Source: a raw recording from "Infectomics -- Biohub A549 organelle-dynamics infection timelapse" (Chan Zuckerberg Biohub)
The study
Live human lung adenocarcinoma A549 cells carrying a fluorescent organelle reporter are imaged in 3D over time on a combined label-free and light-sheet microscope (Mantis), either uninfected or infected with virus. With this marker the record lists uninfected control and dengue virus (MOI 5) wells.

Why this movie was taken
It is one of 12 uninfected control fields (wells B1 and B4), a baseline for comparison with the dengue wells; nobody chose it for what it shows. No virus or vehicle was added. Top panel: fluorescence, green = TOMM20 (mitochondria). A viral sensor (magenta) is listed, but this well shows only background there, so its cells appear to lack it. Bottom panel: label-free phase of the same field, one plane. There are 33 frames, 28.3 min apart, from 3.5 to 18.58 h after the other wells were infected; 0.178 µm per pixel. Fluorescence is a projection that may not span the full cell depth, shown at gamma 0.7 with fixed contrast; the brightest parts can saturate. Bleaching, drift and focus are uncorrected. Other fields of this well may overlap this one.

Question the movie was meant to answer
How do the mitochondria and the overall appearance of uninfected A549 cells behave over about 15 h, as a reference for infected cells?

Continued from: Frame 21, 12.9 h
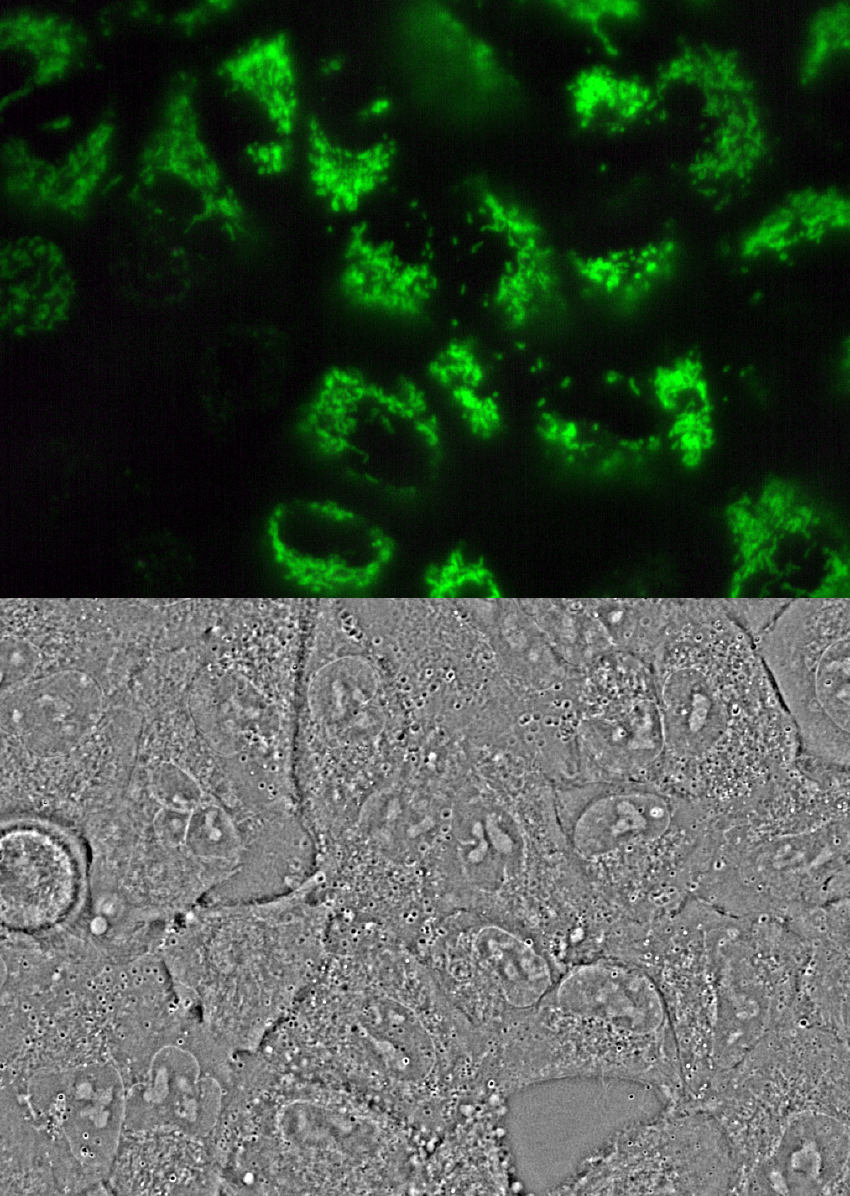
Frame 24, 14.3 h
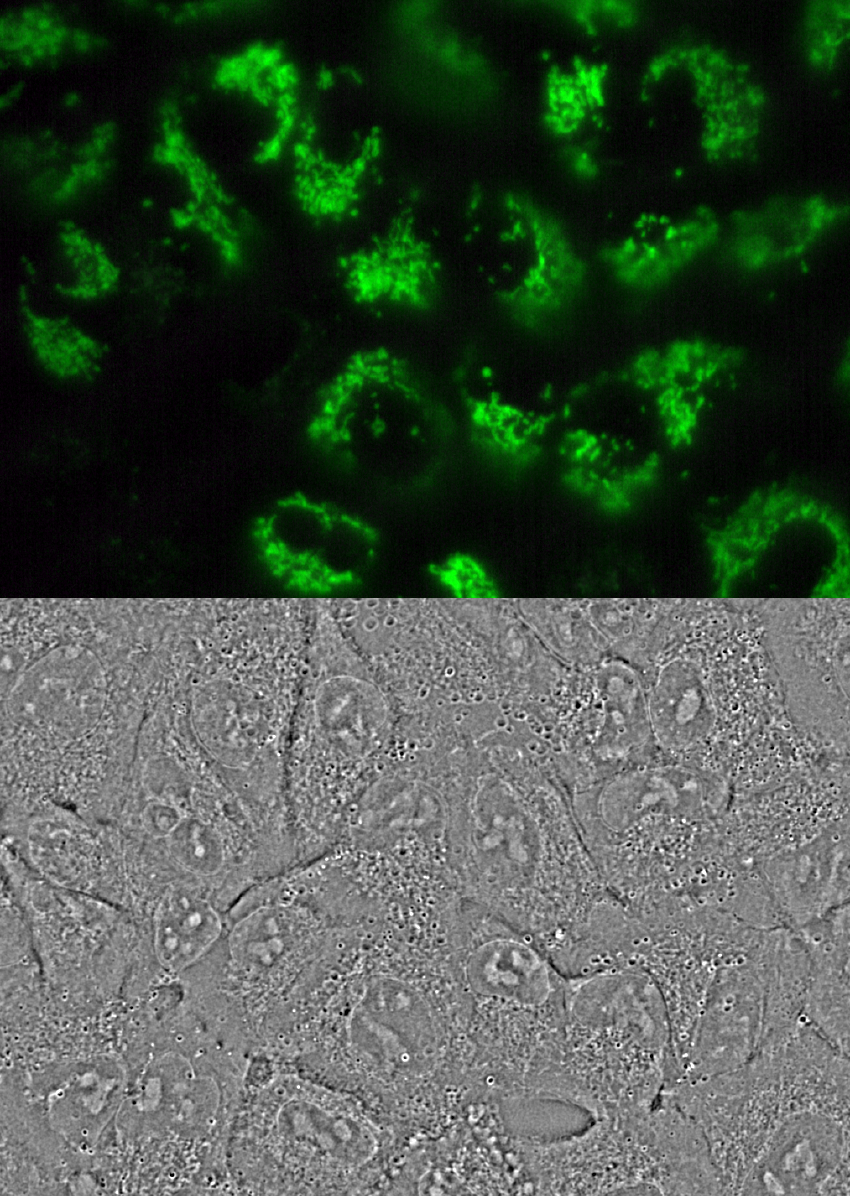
Two divisions finish and their daughters rejoin the sheet within about an hour. At the left edge, two blebbing, rounded daughters are present by 13.4 h; they flatten by 13.9 h, and by 14.3 h each has nucleoli. TOMM20-labelled mitochondria reach both and gather into separate one-sided masses, re-establishing interphase polarity. To their right, the weakly labelled pair spreads back over its bare edges by 13.4 h. Its left daughter already has nucleoli while the right nucleus is still granular, and by 13.9 h both have them. Each keeps its own faint TOMM20 mass on the side away from its sister, so weak labelling passes to both.

The large gap keeps shrinking, by about a quarter up to 13.4 h and then to a thin lens, as bordering cells advance, probably by actin-driven crawling. Above it, one cell's mitochondria shift progressively from the left of its nucleus to below it while the nucleus hardly moves, which fits transport or cytoplasmic flow. Sharp dots now lie within several nuclear outlines while neighbouring masses blur, so a focus shift probably exposes mitochondria beneath nuclei; this is not fragmentation.

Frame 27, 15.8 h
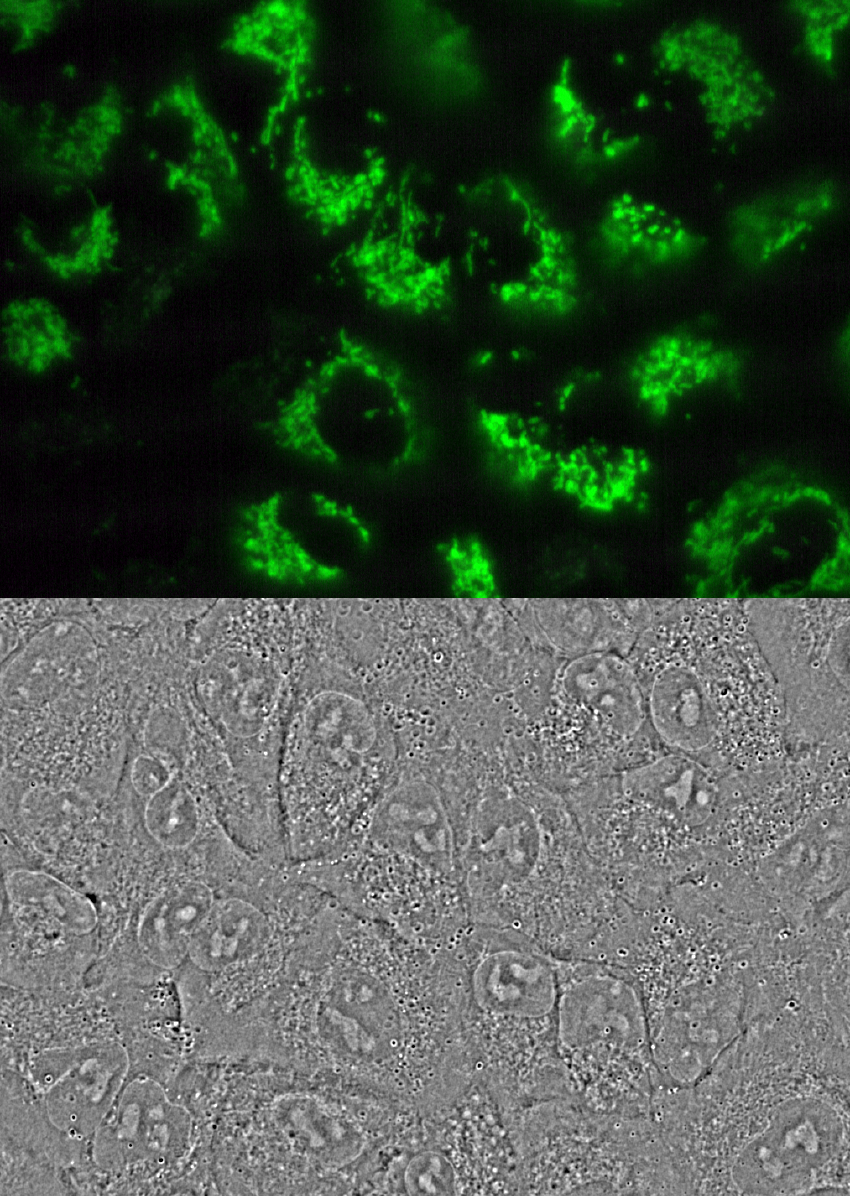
The sheet finishes closing its large gap: the last lens is gone by 14.8 h, with cells meeting where it lay, so no bare substrate remains there. The granule-rich cell beside it then flattens, and by 15.8 h its bright granules are sparser around a clear nucleus, probably because it has spread as neighbours made contact. No cell rounds up or divides, so the earlier run of mitoses has paused in this small field.

Mitochondria follow the nuclei. In an upper-right cell the nucleus changes from a narrow oval to a broader, rounder shape, and a compact TOMM20 mass thins into a curved strip along its edge, probably displaced by the nucleus. Rods and some longer tubules stand out by 15.3 h, and most dots within nuclear outlines disappear, supporting the earlier focus reading rather than a burst of fusion.

In the weakly labelled area, the two daughter nuclei come together and touch without a clear border. Their faint TOMM20 masses stay on opposite outer sides, which favours two neighbouring sister cells over one binucleate cell.

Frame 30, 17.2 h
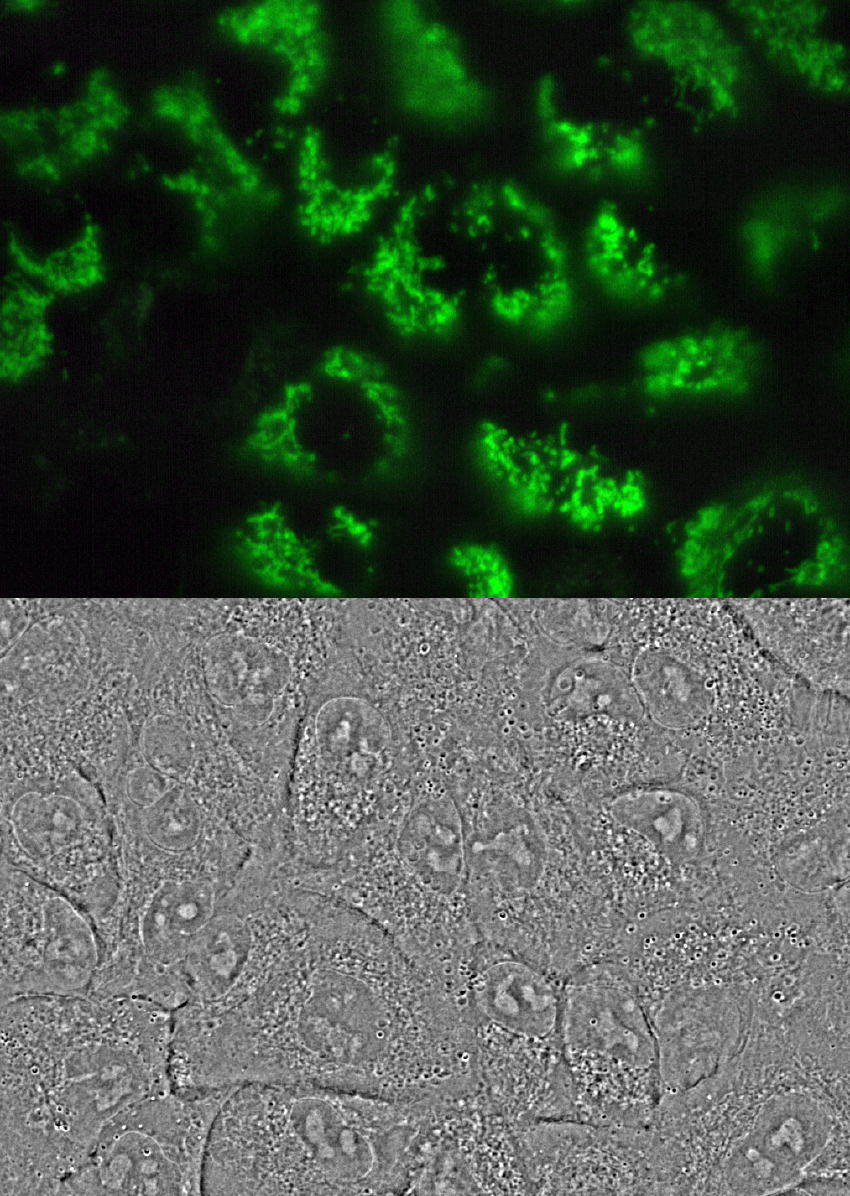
The closed sheet keeps shuffling without dividing: no cell rounds up, furrows or dies, so the mitotic pause continues. Upper right, mitochondria and refractile granules relocate together. In one cell both shift from the nucleus's left side to beneath it. In the cell below, the nucleus becomes broadly outlined by 16.2 h and TOMM20 gathers along its lower left, among the granules. Shared movement suggests the whole cytoplasm reorients around the nucleus, probably through microtubules or cell turning, rather than a mitochondria-specific response.

At the top right corner, a granular cell brings its mitochondria into view and shows a sharp edge by 17.2 h with fine fibres outside it, probably retraction fibres. At the lower left, the ragged opening becomes a continuous border as cells meet. The two weakly labelled sister nuclei shift relative to each other but still touch, each with its faint TOMM20 mass on the far side.

All cells blur at 16.7 h from focus loss; the chunkier organelles at 17.2 h may reflect incomplete refocusing, so fragmentation cannot be claimed.

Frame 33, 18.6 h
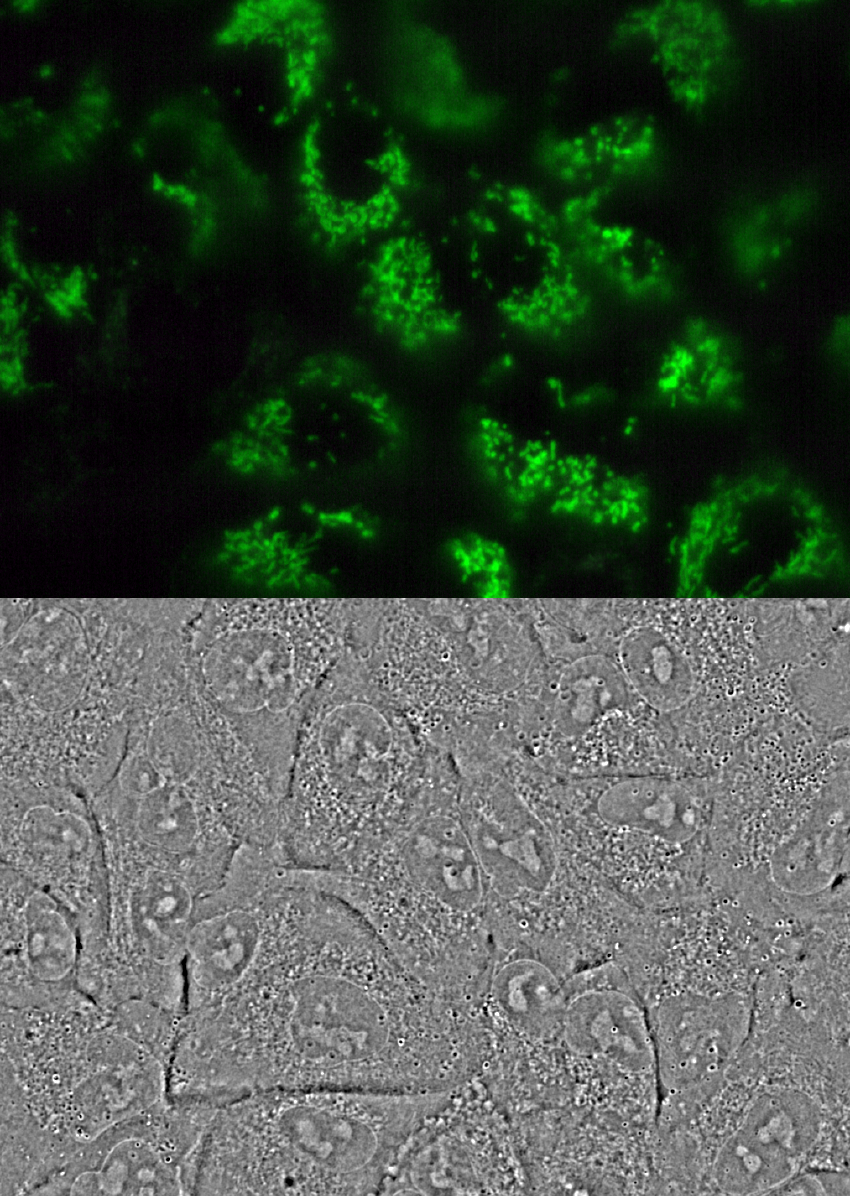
The closed sheet keeps remodelling without dividing or dying, so the mitotic pause lasts to the end of the recording. In the central pair of touching nuclei, mitochondria had bordered one shared clear space. By 18.6 h the left cell's TOMM20 mass overlaps its nucleus and only the right nucleus keeps a clear hollow, probably because nucleus and cytoplasm slide across each other. Above them, mitochondria wrap higher around a nucleus while the refractile granules packed below it loosen, which fits a flattening cell.

In the weakly labelled area, a border now runs up between the two sister nuclei, and each keeps its own faint TOMM20 mass. This confirms two neighbouring cells rather than one binucleate cell.

Distinct rods and short tubules return at 17.6 h, supporting incomplete refocusing at 17.2 h rather than fragmentation. Over 15 h, then, uninfected cells divide, migrate and reposition their mitochondria, yet keep them largely perinuclear; dengue effects must be judged against that movement.

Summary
This A549 sheet closes its gaps, divides and keeps repositioning its mitochondria without virus. At 3.5 h, spread interphase cells carry TOMM20-labelled rods and dots in one-sided perinuclear masses. Cells then spread and slide past one another; the left gap closes by 8.7 h, and the large gap shrinks from about 7 h and closes by 14.8 h as bordering cells advance, probably by actin-driven crawling. The granule-rich central group thins, probably by flattening.

Five cells divide into visible daughters between about 9.6 and 13.9 h, one of them a weakly labelled cell with no rounded stage caught. Two more, at the field's edge, round up (10.1 and 12.0 h) and flatten without a visible daughter pair. Where mitochondria can be seen in dividing cells, they become shorter and dispersed, enter both daughters and gather beside the new nuclei, usually within an hour. This fits known Drp1-driven mitotic fission [PMC8595210], but redistribution during rounding could contribute. From 14.8 h no further division is visible, while nuclei and cytoplasm keep shifting. No death is seen. Mitochondria turn around nuclei over hours, probably through microtubule transport and cell turning.

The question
The movie answers it partly. Uninfected cells keep mostly perinuclear mitochondria as discrete rods and short tubules (3.5, 8.7, 14.3 and 18.6 h), switching between crescents, cups and rings while the sheet stays healthy, divides and closes (8.7 to 14.8 h). Dengue effects must therefore exceed this movement and the brief mitotic rounding and fragmentation; in other work dengue protease cleaves mitofusins in A549 cells and impairs fusion [PMC4696832], so mitotic cells should be excluded when short mitochondria are scored. The movie does not settle whether network length, mitochondrial mass or fusion-fission balance drifts: focus is lost at 5.4, 12.0 and 16.7 h, depth changes alter apparent thickness and brightness, and 28-min spacing prevents following organelles. TOMM20 does not report mitochondrial function. This is one small field, without an infected comparison here.

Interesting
1. Three unequal nuclear profiles lie together in what looks like one upper-left cell, clear by 8.7 h and still together at 18.6 h. This could be a multinucleate or micronucleated cell from an earlier faulty division. I am fairly sure of the nuclei, less sure that they share one cell. DNA, lamin and membrane labels in 3D would test it.

2. Divisions cluster between about 9.6 and 13.9 h, then stop as the last gap closes. Crowding is an unlikely cause: other fields of this well show divisions from about 4 to 18 h, including at 15.8 and 18 h in a nearly closed sheet. Chance in a small field is the simplest reading, with moderate confidence. Counting mitoses across all control fields, with FUCCI and varied seeding density, would test it.

3. Several left-hand cells stay very dim in TOMM20 throughout, yet faint perinuclear mitochondria are resolved in focus, and one such cell passes the same dim label to both daughters. Heritable weak reporter expression therefore fits better than depth; confidence is fairly high. Full-depth imaging with TOMM20 antibody or a mitochondrial dye would test it, and matters for automated scoring.

